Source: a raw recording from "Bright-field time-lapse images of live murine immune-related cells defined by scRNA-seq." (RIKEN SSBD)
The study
The depositors filmed single live mouse cells in bright field, then isolated each with an automated cell picker and profiled it by single-cell RNA sequencing, which gave its type. One set covers three cell lines (T cell, leukemia, hematopoietic progenitor), the other primary blood CD4+ T, CD8+ T and B cells.

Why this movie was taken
It is one of many single-cell recordings that pair live appearance with a sequencing-defined type; it was not chosen for a particular event. This cell was assigned to the hematopoietic progenitor line; the three lines were imaged as a mixture (inferred from the file name). No treatment or stimulus is recorded; medium, temperature and substrate are unknown. Nikon Ti2-E, 20x objective, transmitted light, one focal plane, no fluorescent marker: grey levels are optical contrast and depend on focus. 30 frames, 1 min apart, 0 to 29 min, none dropped or averaged. The field is a 32 x 32 µm crop, enlarged 4x to 0.08 µm per pixel, so fine detail is limited. The crop appears re-centred on the cell in each frame (inferred), so travel across the dish cannot be read.

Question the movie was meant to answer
What do this cell's outline, size and internal texture look like over 29 min, and do they change?

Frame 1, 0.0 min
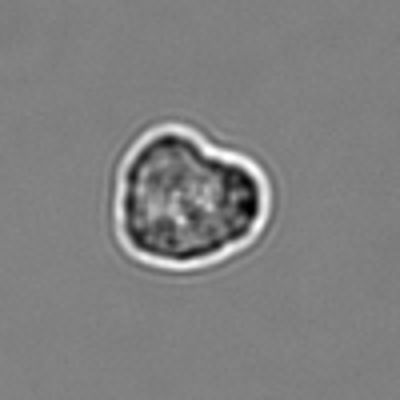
This is a single live mouse cell, assigned by sequencing to a hematopoietic progenitor line. Such cells typically grow loosely attached or in suspension, with a large nucleus in a thin layer of cytoplasm. Beneath the membrane, an actomyosin cortex sets the shape: even tension rounds the cell, while local contraction, weakening or actin polymerization indents it or pushes out a lobe. With no recorded stimulus, the movie probes how much the outline, size and interior change on their own over half an hour, before the cell is picked for RNA profiling.

At the start the cell appears intact but is not round. It measures roughly 10–12 µm across, and its unbroken, sharply refracting edge suggests a membrane still separating dense cytoplasm from medium. A broad lobe bulges from one side, set off from the main body by a notch in the margin, so cortical forces are probably uneven. The lobe could be a protrusion or a trailing uropod; one frame cannot give a direction, and a cleavage furrow is less likely because the indentation is deep on one side only. Granules, probably organelles and vesicles, fill the interior, with the strongest contrast in the lobe. The nucleus has no clear border in this unlabelled view.

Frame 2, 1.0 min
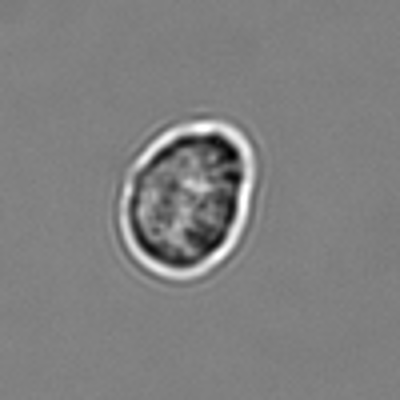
The progenitor has reshaped its cortex within a minute: the deep one-sided notch is gone and the margin now runs as a nearly smooth oval, about 9 by 11 µm inside its refracting edge. Such quick smoothing favours a change in actomyosin tension over growth, and it weakens the furrow idea further, since a cleavage furrow would be expected to deepen.

The lobe has probably been partly drawn into the body rather than lost. The strongly contrasting granules still crowd one end, now the narrower pole of the oval, and only a slight dent remains beside it. That pole points in a different direction, so the cell may have swung or rolled, or the lobe may have shifted around the margin; one-minute sampling cannot separate these.

The projected outline is slightly smaller, but a rolling or rounding cell can change its outline without losing volume. The unbroken edge and retained texture give no sign of lysis.

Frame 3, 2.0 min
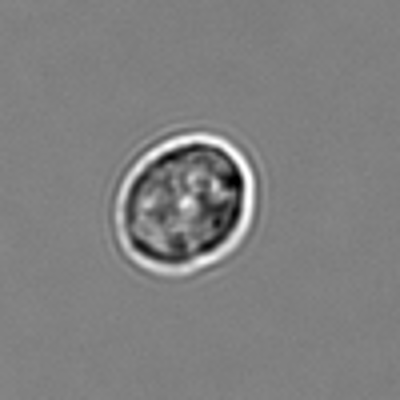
The progenitor continues to round up, as expected if cortical tension is evening out around the cell. The narrow, granule-rich pole has broadened into the body and its flanking dents have smoothed away, leaving a blunter oval of roughly 10 by 9 µm inside the refracting edge. The change is smaller than in the first minute, so most of the lobe's absorption was probably fast. The cortex is not yet uniform: a shallow dent now marks a different stretch of the margin, perhaps a weak local contraction.

The interior has rearranged too. A few compact bright spots, one near the centre, stand out where the texture was more diffuse, while one strongly contrasting patch still sits against the membrane near the former pole. These could be vesicles or organelles moving, but a slight roll or focus shift would also change which structures show. The slightly shorter outline, with its edge intact, fits rounding without requiring volume loss.

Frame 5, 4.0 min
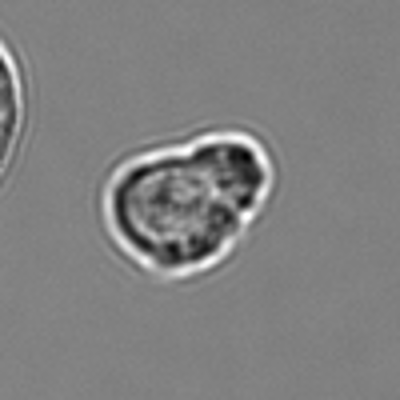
The progenitor has reversed its rounding and pushed out a broad lobe again, so the smooth oval was a pause between deformations, not a settled shape. By 3 min one corner had become pointed and pale, with shallow dents elsewhere; by 4 min the lobe there was about 5–6 µm wide, packed with strongly contrasting granules, and the cell had lengthened to about 12 µm inside its edge.

Local cortical weakening or actin-driven protrusion may have opened the corner, and contraction at the waist may then have squeezed cytoplasm and organelles into it. Dents now flank the lobe on both sides, but its unequal size and the earlier lobe's rapid absorption argue against a division furrow. The rounder body looks finer-textured and probably holds the nucleus, with granules crowded beside and beyond it.

A neighbouring cell has come into view without contact, and the progenitor's own displacement explains this: against the faint background texture it shifted about 5 µm during the last minute, toward the neighbour and away from its lobe. The lobe therefore lay on the trailing side, as a uropod would, although passive drift could carry the cell the same way.

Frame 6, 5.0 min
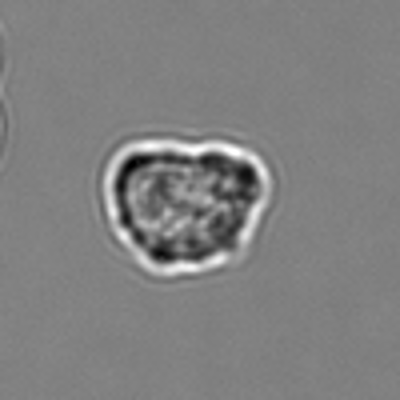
The progenitor is partly taking its second lobe back into the body, as it did with the first. The sharp dent on one flank has filled out into a nearly straight margin, while the opposite one persists as a shallow notch; the waist has opened and the cell is now a blunt, angular shape of about 11.7 by 9 µm inside its edge. A narrowing that relaxes this soon is further evidence against a cleavage furrow. Release of contraction at the waist, or renewed tension over the lobe, could each let cytoplasm flow back.

The cortex has not evened out: new shallow dents and a small corner with a faint edge, on the side where the waist opened, suggest several weak, shifting sites of contraction or protrusion. The faint edge could also be membrane tilted out of focus.

Dark granules still mark the former lobe, which is not yet fully absorbed, but the body looks coarser and more streaked, from mixing or a slight roll.

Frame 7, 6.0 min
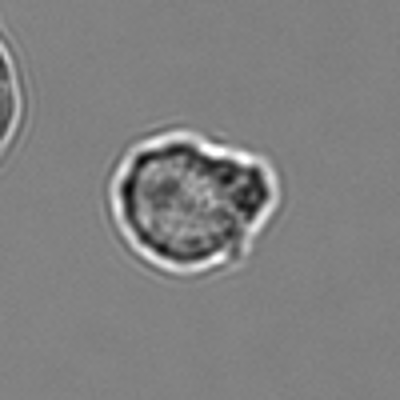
The progenitor has stopped absorbing its second lobe and is separating again into a rounded body and a narrower, granule-packed pole. The body margin has bulged into a smooth arc, filling the dents seen a minute ago, while the flank beside the lobe now slopes inward. Tension has probably evened out over the body while the cortex near the lobe stays contracted. Total length is still about 11.5–12 µm, so this looks like redistribution rather than swelling.

The body's coarse streaks have given way to finer, paler texture, with dark granules concentrated in the lobe. A large nucleus probably fills much of the body and leaves organelles crowded at the pole, although a roll or focus shift could add to this contrast.

The faint corner at the waist has become a small, pale projection without visible granules. Its persistence and growth favour a small bleb or thin actin-rich protrusion over tilted membrane alone.

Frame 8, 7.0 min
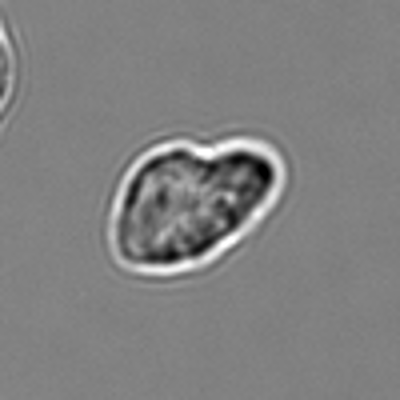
The progenitor has stretched along the body-to-lobe axis, from about 11.5–12 to nearly 14 µm inside its edge, and narrowed from about 9.3 to 8.7 µm. This simultaneous lengthening and thinning, at nearly constant outlined area, suggests redistribution of contents rather than swelling. The lobe has broadened into a smooth, rounded end, while the body's arc has drawn out into a blunt corner at the opposite end. Probably, contraction along the flanks squeezed cytoplasm toward both ends, perhaps helped by actin protrusion at the lobe.

A notch has sharpened on one flank only, with the other nearly straight, recalling the first frame. Local cortical contraction still explains this better than a furrow. The small pale projection at the waist is gone, leaving a smooth margin, so it was probably a short-lived bleb or ruffle that retracted, though it may have turned out of view.

Dark material now caps the lobe tip and also lines the straight flank, with a streakier body between. Organelles have probably spread out of the lobe, although a roll could contribute.

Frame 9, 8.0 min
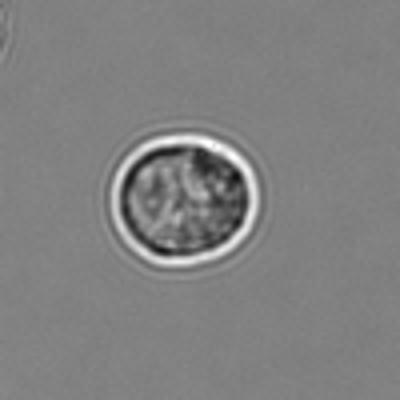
The progenitor has pulled itself in from an elongated, two-ended form to a nearly round one within a minute, its most complete rounding so far. It has shortened from nearly 14 to about 10 µm inside its edge, while its width is now about 8.5–9 µm. The notch has filled out, leaving only slight flattening there, and the blunt far corner is gone. Probably, local contraction relaxed and more even cortical tension drew both ends inward. The smaller outline fits a cell that has become thicker, without needing volume loss. Filling of the notch again argues against a cleavage furrow.

The contents have not evened out with the surface: dark granules still crowd the former lobe's side, including a patch beside the old notch, while the other side is paler, with curved bands. This suggests the nucleus and organelles kept their arrangement as the cortex relaxed, with little rolling. The bands might be nuclear folds, but no nuclear border is resolved.

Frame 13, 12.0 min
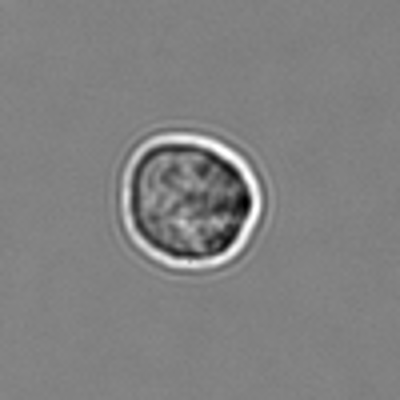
The progenitor finished rounding and held that shape for about two minutes, its calmest spell so far, before its cortex became uneven again. At 9 and 10 min it was almost circular, a little over 9 µm across inside its edge, as expected if cortical tension was nearly uniform. It was still displaced by about 2 µm per minute against the faint background texture, so its movement needs no lobe and may be drift or rolling. By 11 min parts of the margin had flattened, and by 12 min one side had drawn out into a blunt corner beside a straightened, slightly indented flank, at little change in overall size. Local contraction next to a weaker or actin-pushed patch could produce this.

The corner forms on the side that has looked darker since the lobe was absorbed, and dark material now fills its tip. The cell may have kept organelles there, beside an off-centre nucleus, but the texture between is replaced almost completely each minute, and the refracting edge is also brighter on that side, so uneven lighting may contribute. A pointed corner preceded the second lobe, so another may be starting. A neighbour came into view and left without contact, so touch did not trigger this.

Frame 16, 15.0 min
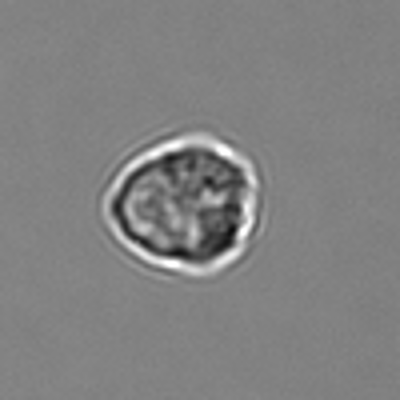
The progenitor did not turn its granule-rich corner into a third lobe. It absorbed the corner and a few minutes later drew out the opposite, paler side, so a pointed corner does not reliably predict a lobe. By 13 min it was nearly round again. By 14 min the granule-rich side had flattened, and within the next minute the pale side tapered to a blunt point, lengthening the cell from about 9.7 to 11 µm inside its edge.

At the same time the granule-rich margin became scalloped, with several small dents and bumps. Contraction there may be wrinkling the membrane and pushing cytoplasm toward the opposite pole, although small blebs or ruffles would look similar. The pale margin had a fainter edge before it extended, perhaps from local thinning or tilt.

Dark granules remain mostly on the scalloped side, although light falling unevenly on the cell may deepen that contrast. The arrangement might suggest a contractile rear, but between 14 and 15 min the cell was displaced about 7 µm across the axis from granules to taper, not along it. Drift or rolling explains that better than crawling toward the tapered end.

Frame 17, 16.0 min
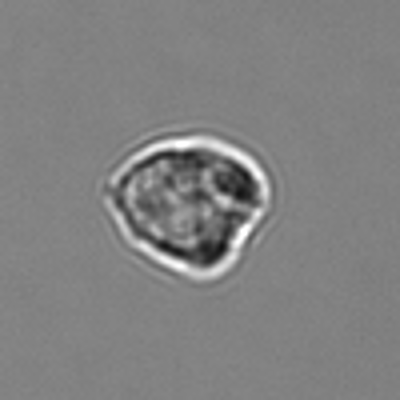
The progenitor has consolidated its uneven cortex: the several small scallops on the granule-rich side have given way to one broad, shallow indentation, with a rounded bulge on one flank and a blunt corner on the other. Probably, contraction has concentrated in the stretch between them, pushing cytoplasm to either side, although actin-driven protrusion of the bulge could leave the same dent. The indentation is again one-sided, so it does not suggest a furrow.

The granules have divided accordingly, with one dark cluster filling the bulge and another the corner, and a pale band running inward between them. That band may be a membrane fold or a granule-poor zone; a pale patch lay nearby a minute ago.

The opposite pole has sharpened as the cell lengthened slightly, from about 11 to 11.5–12 µm inside its edge. The edge fades at that tip, probably where the membrane is thin or tilted; the retained contents argue against rupture.

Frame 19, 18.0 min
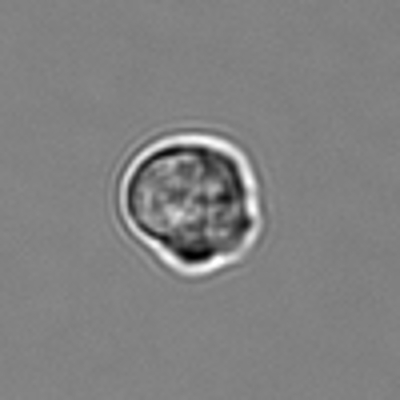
The progenitor has pulled in both ends in turn, returning to a compact form while keeping its granule-rich side uneven. By 17 min the tapered pale pole had become a broad arc, as the bulge across the cell drew out into a corner. A minute later that corner was largely absorbed, shortening the cell from about 11.5 to 10.4 µm inside its edge. Probably, tension rose over the pale pole first and pushed cytoplasm across, then evened out. The pale tip's faded edge is now continuous, supporting thin or tilted membrane there rather than rupture.

The granule-rich margin still has a shallow dent between two small bumps, each holding dark material; the larger patch now looks like a cap against the membrane. Persistent contraction on this side would explain the uneven margin. The cap could be packed organelles, or the bump's curved surface and uneven lighting could darken it. At 17 min a rounded darker spot stood out in the pale region, possibly a nucleolus, but it is no longer distinct, so a roll or focus shift remains possible.

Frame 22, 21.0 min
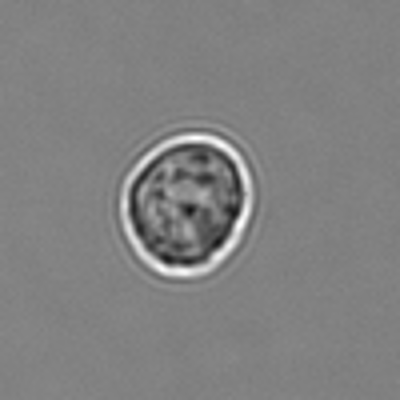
The progenitor has rounded up a second time and is already losing that shape, so near-uniform cortical tension seems to be a state it visits briefly. Within a minute of 18 min, both bumps and the dent between them vanished, leaving a nearly perfect circle about 9.2 µm across inside its edge. At 20 min it was still almost circular, with slight flattening on the granule-rich side, and now the cell is a blunt oval of about 10.3 by 8.7 µm. A straightened, faintly dented flank lies on that side, and a low corner opposite. Contraction has probably resumed in the same region, though a stiffer patch of cortex could also flatten there.

The dark cap disappeared along with its bump, so the bump's curvature probably helped to darken it. Dark patches returned to that side at 20 min but are now more scattered. Meanwhile the compact cell was displaced about 5–6.5 µm per minute against the faint background texture, without any lobe. That favours drift or rolling, and rolling would also reshuffle the visible interior. A compact dark spot near the centre could be a nucleolus or a granule.

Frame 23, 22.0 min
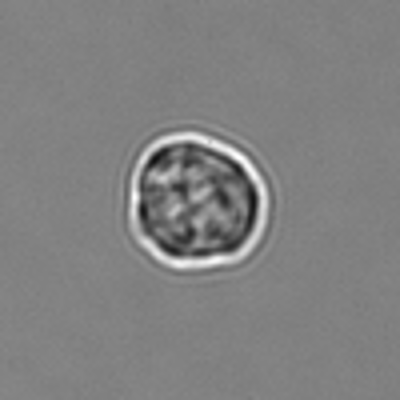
The progenitor has moved its cortical unevenness to other parts of the margin while staying compact. The flank that was straight and faintly dented a minute ago has filled out into a smooth arc, and the low corner opposite has rounded. The margin now has a new flattened stretch, with two shallow dents on the far side of the cell separated by a blunt bulge. The oval has become a rounded polygon about 9.3 µm across inside its edge, so the change is redistribution rather than growth. Probably, several weak contractions relaxed and others started, although a partial turn of the cell could carry old flat stretches to new positions.

The interior offers no fixed landmark to decide between these. The compact central spot is gone, replaced by coarse dark patches and short pale streaks throughout, which weakens its reading as a nucleolus. No granule-rich side is now evident, so neither a stable internal polarity nor contraction in one fixed region is supported here.

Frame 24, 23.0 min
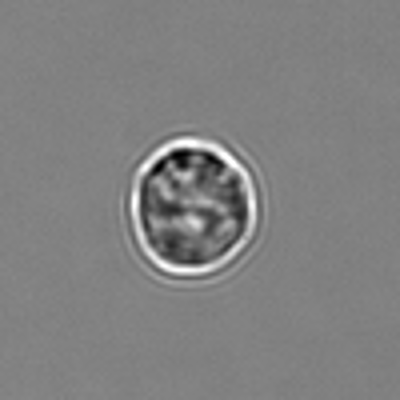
The progenitor has smoothed its margin again while narrowing slightly, going from a rounded polygon about 9.3 µm across to an oval of roughly 9.5 by 8.6 µm inside its edge. The two shallow dents and the blunt bulge between them are replaced by one continuous arc, so those contractions probably relaxed within a minute. Tension is still not quite even: two straightened flanks converge on the opposite, slightly tapered pole, and low corners remain along the sides. The small change in outline fits redistribution or a partial turn, without requiring volume loss.

Strongly contrasting patches now line the membrane at the tapered pole, while the rest of the interior holds softer bands. The opposite pole is also curved but lacks such a cap, so curvature alone is a weaker explanation than I suggested at 21 min. Organelles may have gathered there again, or a roll may have brought them into focus; either way, the internal asymmetry appears to come and go.

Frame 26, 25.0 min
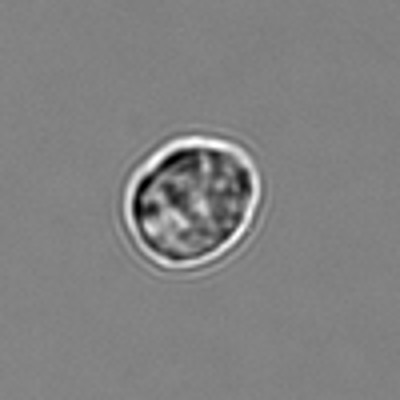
The progenitor briefly thinned or tilted one stretch of its margin, then restored a continuous edge and settled into a slanted oval. At 24 min the pole opposite the dark cap lost its sharp refracting edge and became a pale, granule-poor rim with faint lines, while the rest stayed domed. Probably a thin actin-rich ruffle or shallow bleb spread there and was withdrawn. A tilt of the cell could also shade one side dark and fade the other. The edge's recovery within a minute, with contents retained, argues against rupture.

The cell now measures about 10 by 8.3 µm inside its edge, its long axis having swung, with shallow dents on two opposing flanks. These dents are slight and unaligned, so uneven cortical contraction explains them better than a furrow. The strongest dark band follows a flattened, dented flank, which further weakens curvature as its cause. The pale margin opposite the cap recalls 14–16 min, but this time no tapered end followed.

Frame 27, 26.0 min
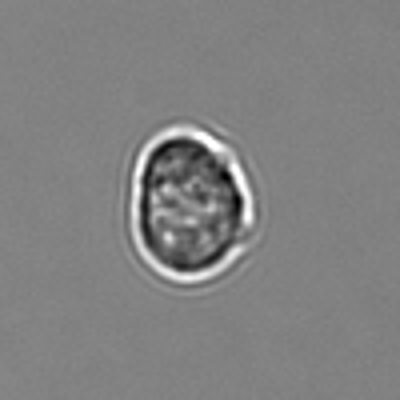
The progenitor has made a small, pale corner on one flank while lengthening slightly, so its cortex is again locally weak or pushed outward. The sharp refracting edge breaks at this corner, which projects about 1 µm and holds no visible granules. A shallow bleb or thin actin-rich ruffle would look like this, as would membrane tilted out of focus. It resembles the projection at 5–6 min and the faint margin at 24 min, both of which resolved quickly. The dense contents show no outflow, so rupture is unlikely.

A second, weaker break with a shallow dent lies along the same flank, and the stretch between is nearly straight, probably under tension. The opposite side is smooth. The cell now measures about 10.7 by 8 µm inside its edge, with its long axis turned again, fitting redistribution or a partial roll.

The strongest dark patches have switched to the straightened flank, and the interior is finer-textured. Dark material again follows a flattened margin, so it may partly reflect local surface shape rather than packed organelles.

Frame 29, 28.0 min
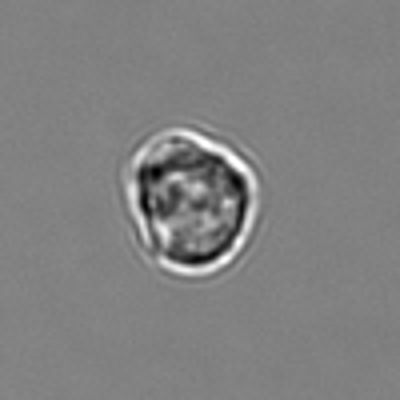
The progenitor has withdrawn one small projection and opened a larger pale cap at a pole, so its cortex keeps yielding at new places. At 27 min the corner was still about 1 µm high and now enclosed a dark dot, while the opposite flank drew inward. That one-sided indentation probably reflects local contraction and filled out within a minute, again unlike a furrow. By 28 min the corner was gone and the cell had become shorter and wider, about 10.3 by 8.8 µm inside its edge.

The new cap, roughly 2 µm deep, is granule-poor and separated from the contents by a curved dark band. In a broad bleb, membrane lifts off the cortex and fluid enters ahead of organelles, so the band could be old cortex or the organelle boundary; a ruffle or tilted membrane could look similar.

Another edge break, beside a pale streak, lies on the formerly indented flank, probably a fold or thin rim. The retained contents argue against rupture.

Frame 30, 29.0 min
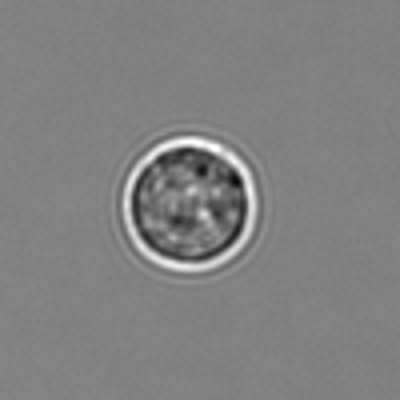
The progenitor has withdrawn its pale cap and rounded up for a third time, becoming a nearly perfect circle about 9.1 µm across inside its edge. Within a minute the other edge break and the dents also disappeared, so the cortex has probably regained nearly even tension. This quick recovery suits a retracting bleb or ruffle, and the sealed edge with retained contents again argues against rupture.

The diameter closely matches the rounded states at 9–10 and 19 min. If the cell is near-spherical each time, its volume has changed little, and the intervening shapes mainly redistributed its contents.

The broad dark bands have given way to a thin, even rim, supporting a surface-shape contribution to them. One dark patch remains against the membrane near its previous position, with a compact dark spot nearby; these could be organelles, but no nuclear border is resolved. Over 29 min, outline and texture changed repeatedly without lasting growth or division, though the cause remains unknown.

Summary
The shape of this hematopoietic progenitor probably reflects a contest between actomyosin tension, which rounds it, and local contraction, cortical weakening or actin protrusion, which deforms it. It began with a one-sided lobe (0 min) that was absorbed within a minute. A second, granule-packed lobe formed by 4 min, partly relaxed at 5 min and separated again at 6 min, and the cell stretched to nearly 14 µm at 7 min. It then rounded at 8–10 min. From 11 to 18 min it made smaller corners, dents and a tapered pole, with a scalloped margin opposite at 15 min. It rounded again at 19–20 min, became oval or polygonal at 21–23 min, and showed brief pale rims and projections at 24–28 min. It ended nearly circular at 29 min. Notches repeatedly filled out, so none behaved as a cleavage furrow. Contents stayed enclosed, with no sign of lysis. Against the faint background texture the cell was also displaced, by about 3 µm per minute and mostly one way until 23 min, then little in net. It moved whether lobed or circular, so drift or rolling is more likely than lobe-driven crawling. No molecule was labelled, so these mechanisms are inferred.

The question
The movie answers the descriptive question clearly for outline and partly for size and texture. The outline changed repeatedly: lobed at 0, 4 and 6–7 min, tapered at 15–16 min, oval at 23 min, and nearly circular at 9–10, 19–20 and 29 min. Size showed no lasting growth. The inner diameter was about 9.0–9.3 µm in each circular state, suggesting stable volume if the cell was near-spherical, but one focal plane cannot measure volume. Outlined area was about a fifth larger in the lobed states (4–7 min), as expected if the cell flattens when it deforms. Texture changed almost every minute, from granules crowded in a lobe (0, 6 min) to coarse bands (23 min) and finer mottling (29 min); it was best preserved from 5 to 6 and 7 to 8 min. Organelle movement, rolling and focus cannot be separated. The movie does not show why the cell changed.

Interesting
1. The cell's deformations shrank: the length-to-width ratio peaked near 1.5 at 7 min and later reached only about 1.3 (26–27 min). Its cortex may have calmed after handling, or this may be chance. Confidence is low with one cell, and another progenitor from the set also alternated between lobed and nearly circular. Longer recordings of many cells, with temperature control and myosin or Arp2/3 inhibitors, would test this.

2. The cell made pale, granule-poor projections that lasted one to a few minutes (5–6, 24, 26–28 min). They could be blebs or actin ruffles, and tilted membrane remains possible. Other cells' blebs retract over about 1–2 min [PMC4632591], which fits without deciding. I am moderately sure they are real, but unsure of their type. Imaging membrane and F-actin every few seconds would help, since a new bleb should initially lack cortical actin.

3. Dark material crowded the early lobes and stayed toward one side until about 20 min, then scattered. This could mean temporary polarity, with organelles beside an off-centre nucleus. Confidence is low: the same side had the brighter refracting edge, so uneven lighting may contribute, and the texture between was replaced each minute. The second lobe lay on the trailing side at 4 min, but displacement and dark side showed no consistent relation afterwards, unlike a leukemia cell from the same set whose tail usually trailed. Nuclear, mitochondrial and centrosome labels in 3D, with uncropped tracking of many cells, would separate polarity from lighting, and crawling from drift.

